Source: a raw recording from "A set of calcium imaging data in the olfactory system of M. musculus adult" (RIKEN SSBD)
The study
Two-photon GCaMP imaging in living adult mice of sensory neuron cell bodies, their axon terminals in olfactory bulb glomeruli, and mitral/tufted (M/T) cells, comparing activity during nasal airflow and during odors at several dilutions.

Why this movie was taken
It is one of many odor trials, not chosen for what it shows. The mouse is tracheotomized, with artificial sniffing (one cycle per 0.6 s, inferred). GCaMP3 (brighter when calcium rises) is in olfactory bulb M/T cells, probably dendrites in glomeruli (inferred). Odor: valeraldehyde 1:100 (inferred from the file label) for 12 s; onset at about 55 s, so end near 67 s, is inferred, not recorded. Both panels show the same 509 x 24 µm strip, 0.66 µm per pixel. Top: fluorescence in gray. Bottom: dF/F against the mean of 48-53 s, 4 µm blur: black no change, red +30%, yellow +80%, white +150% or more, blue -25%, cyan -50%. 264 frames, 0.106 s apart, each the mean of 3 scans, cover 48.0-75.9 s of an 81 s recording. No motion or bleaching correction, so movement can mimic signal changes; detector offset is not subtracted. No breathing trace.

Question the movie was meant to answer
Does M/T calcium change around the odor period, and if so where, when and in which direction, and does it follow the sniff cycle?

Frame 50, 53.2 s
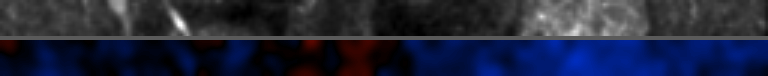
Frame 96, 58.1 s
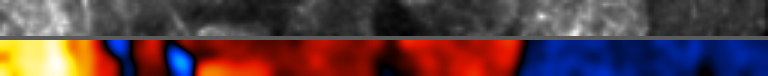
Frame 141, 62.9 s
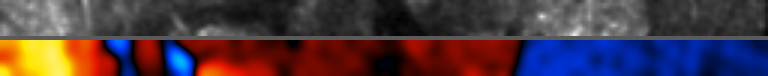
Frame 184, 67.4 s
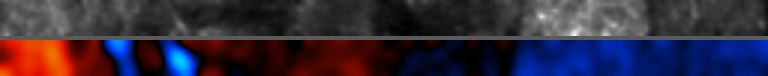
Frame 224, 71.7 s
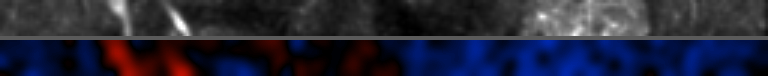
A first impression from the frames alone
Odor advances the airflow-driven calcium peak by about 0.1 s and lowers the mean without abolishing the rhythm. Seen in the movie: the tufts cycle every 0.6 s throughout. During odor the swing shrinks to about two-thirds around a mean 5-26% below baseline, and the peaks come about one frame (about a sixth of a sniff) earlier. They return to their pre-odor time afterwards. My notes record the same shift in all four trials. Known from other work: odors can change when in the sniff M/T cells fire. Inference: odor turns this glomerulus from a late, long airflow response into an earlier, truncated one. This could come from inhibition rising within each sniff, or from receptor neurons that are less mechanically driven in odor. A timing code for an odor that only suppresses this glomerulus would be notable. The shift is only about one sample per cycle, and scattered light from excited neighbours with a different phase could pull it.

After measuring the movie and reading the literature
Odor makes one glomerulus peak earlier each sniff
In one olfactory-bulb glomerulus that pulses with every puff of air, an odor made the calcium pulses come about 0.09 s earlier in 4 of 4 trials; the timing changed in the first odor sniff, while the glomerulus dimmed by about a fifth more gradually, and both took a few seconds to recover.

First, what could not be tested: there is no blank, airflow trace, second odor, second dilution or receptor-axon recording, and all four trials are of one glomerulus in one animal. What follows is a repeatable event with an untested cause.

The timing change is real. In the glomerulus core the 0.6 s calcium rhythm comes 91-99 ms earlier during odor in 4 of 4 trials, against 1-5 ms scatter before odor. Its swing falls to 69-76% and its mean to 77-80%; about 10% of the mean never returns, so rundown may explain up to half of that loss. The phase returns to within 5 ms. Averaging three scans per frame blurs all periods alike and should not make a shift.

It belongs to this glomerulus. The shift is nearly equal across the core and collapses within about 5-10 um outside the right border. Right neuropil, in phase before odor, moves 9-20 ms. That argues against changed airflow, but the neuropil's own rhythm weakens and other dim regions also advance, so an airflow change is not excluded. Scattered light fails: the change exceeds any neighbor's oscillation, and subtracting neighbors enlarges it.

The reader's mechanism is partly supported. A response merely cut short should keep its start; here trough and rise also advance. In the first odor sniff, the glomerulus overshoots the pre-odor prediction by 6-9 units and then falls below it, in 4 of 4 trials, beginning before most of its neighbor's rise. So odor does not only suppress it. Against extra drive throughout: in the sustained period raw fluorescence is below the pre-odor waveform at every phase in all four trials, and early extra drive appears only after deconvolution. Early excitation with later suppression is my leading inference, at about even odds; receptor-level change and late inhibition remain.

Timing and mean level separate at onset: 90% of the shift is reached by 55.3 s, half the fall in mean only at 56.0-56.5 s, 4 of 4. Slow indicator decay and the overshoot may explain part of that delay, and the swing itself shrinks at once. At offset they do not separate: both recover over about 3-4 s, so I withdraw the idea that timing persists longer.

This is probably ordinary for its source, likely Iwata et al. 2017, which I could not open and recall as reporting odor-evoked phase shifts. The nearest opened paper, PMC7378796, reports a 62 ms advance in putative mitral cells with excitation. Left as possibly new is an advance with a net lower mean, and its first-sniff onset, in one glomerulus.

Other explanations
1) Late-in-sniff inhibition alone (about 15%). For: the removed component peaks about 75 ms after the original peak, and sustained raw fluorescence is everywhere below pre-odor. Against: the trough and rise also advance, and the first odor sniff overshoots, 4 of 4.
2) Receptor-neuron change, such as suppressed mechanical drive or earlier odor input (about 25%). Not testable here. PMC8059884 finds M/T suppression usually accompanied by reduced glutamate.
3) Changed airflow or valve artefact (about 5%). Against: right neuropil, in phase before odor, shifts only 9-20 ms; period unchanged. For: its swing falls about 35-45%, and the dim and shaft regions also advance. Without a blank it is not excluded.
4) Scattered light (about 3%). Against: the needed change (4.9-6.5 units) exceeds every neighbor's odor oscillation (at most 3.3), subtraction enlarges the advance to 103-121 ms, and the first-sniff excess starts before most of the neighbor's rise.
5) Indicator kinetics (about 2%) as cause of the advance: faster decay should enlarge the swing, which shrank (inference). They may explain part of the slower fall of the mean.
6) Motion or aliasing (under 1%).

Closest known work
- PMC7378796 (opened), nearest opened: putative mitral cells advance spikes from about 269 to 207 ms after inhalation (62 ms) during excitatory odor responses; putative tufted cells do not. Same: odor-evoked advance of similar size. Differs: goes with increased firing in single cells; here the mean of a whole glomerulus falls. Left as new: an advance with a net lower mean, and its onset order, in one glomerulus.
- PMC8059884 (opened): diverse inhalation-linked glutamate and M/T calcium dynamics; suppression usually goes with reduced glutamate. No phase shift of an airflow rhythm in the passages read.
- PMC10957668 (opened): mitral and tufted cells fire at different sniff phases; no match to the shift.
- Iwata et al. 2017 (no PMC id found, not opened): from title and memory, the same phenomenon in general.

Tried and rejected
Scattered light: rejected by vector size, border map, subtraction and onset order. Motion: rejected. Pure truncation: not supported. Timing outlasting level after odor: tested and dropped. Forced pre/post agreement: the first fit shared one period and so assumed the return; redone at a nominal 0.600 s. Post-odor period fits of 0.602 s reflect relaxing phase.
Projection and averaging: each frame is the mean of 3 scans (0.106 s), which blurs the cycle equally before and during odor, so it shrinks swings but should not create a shift (inference). The display dF/F and its baseline were not used. 8-bit gamma-coded pixels and unsubtracted offset affect percentages and deconvolved drive, not the main phase. The 48-76 s excerpt leaves only 4-5 s of recovered signal.
Results against a simple story: dim region (410-510) advances about 30 degrees and stays 35-48 ms early late after odor, and right neuropil stays 9-27 ms early, so return is complete only in the glomerulus; shafts near 115-190 advance while losing most of their rhythm, and the trial 22 shaft brightens instead of dimming.

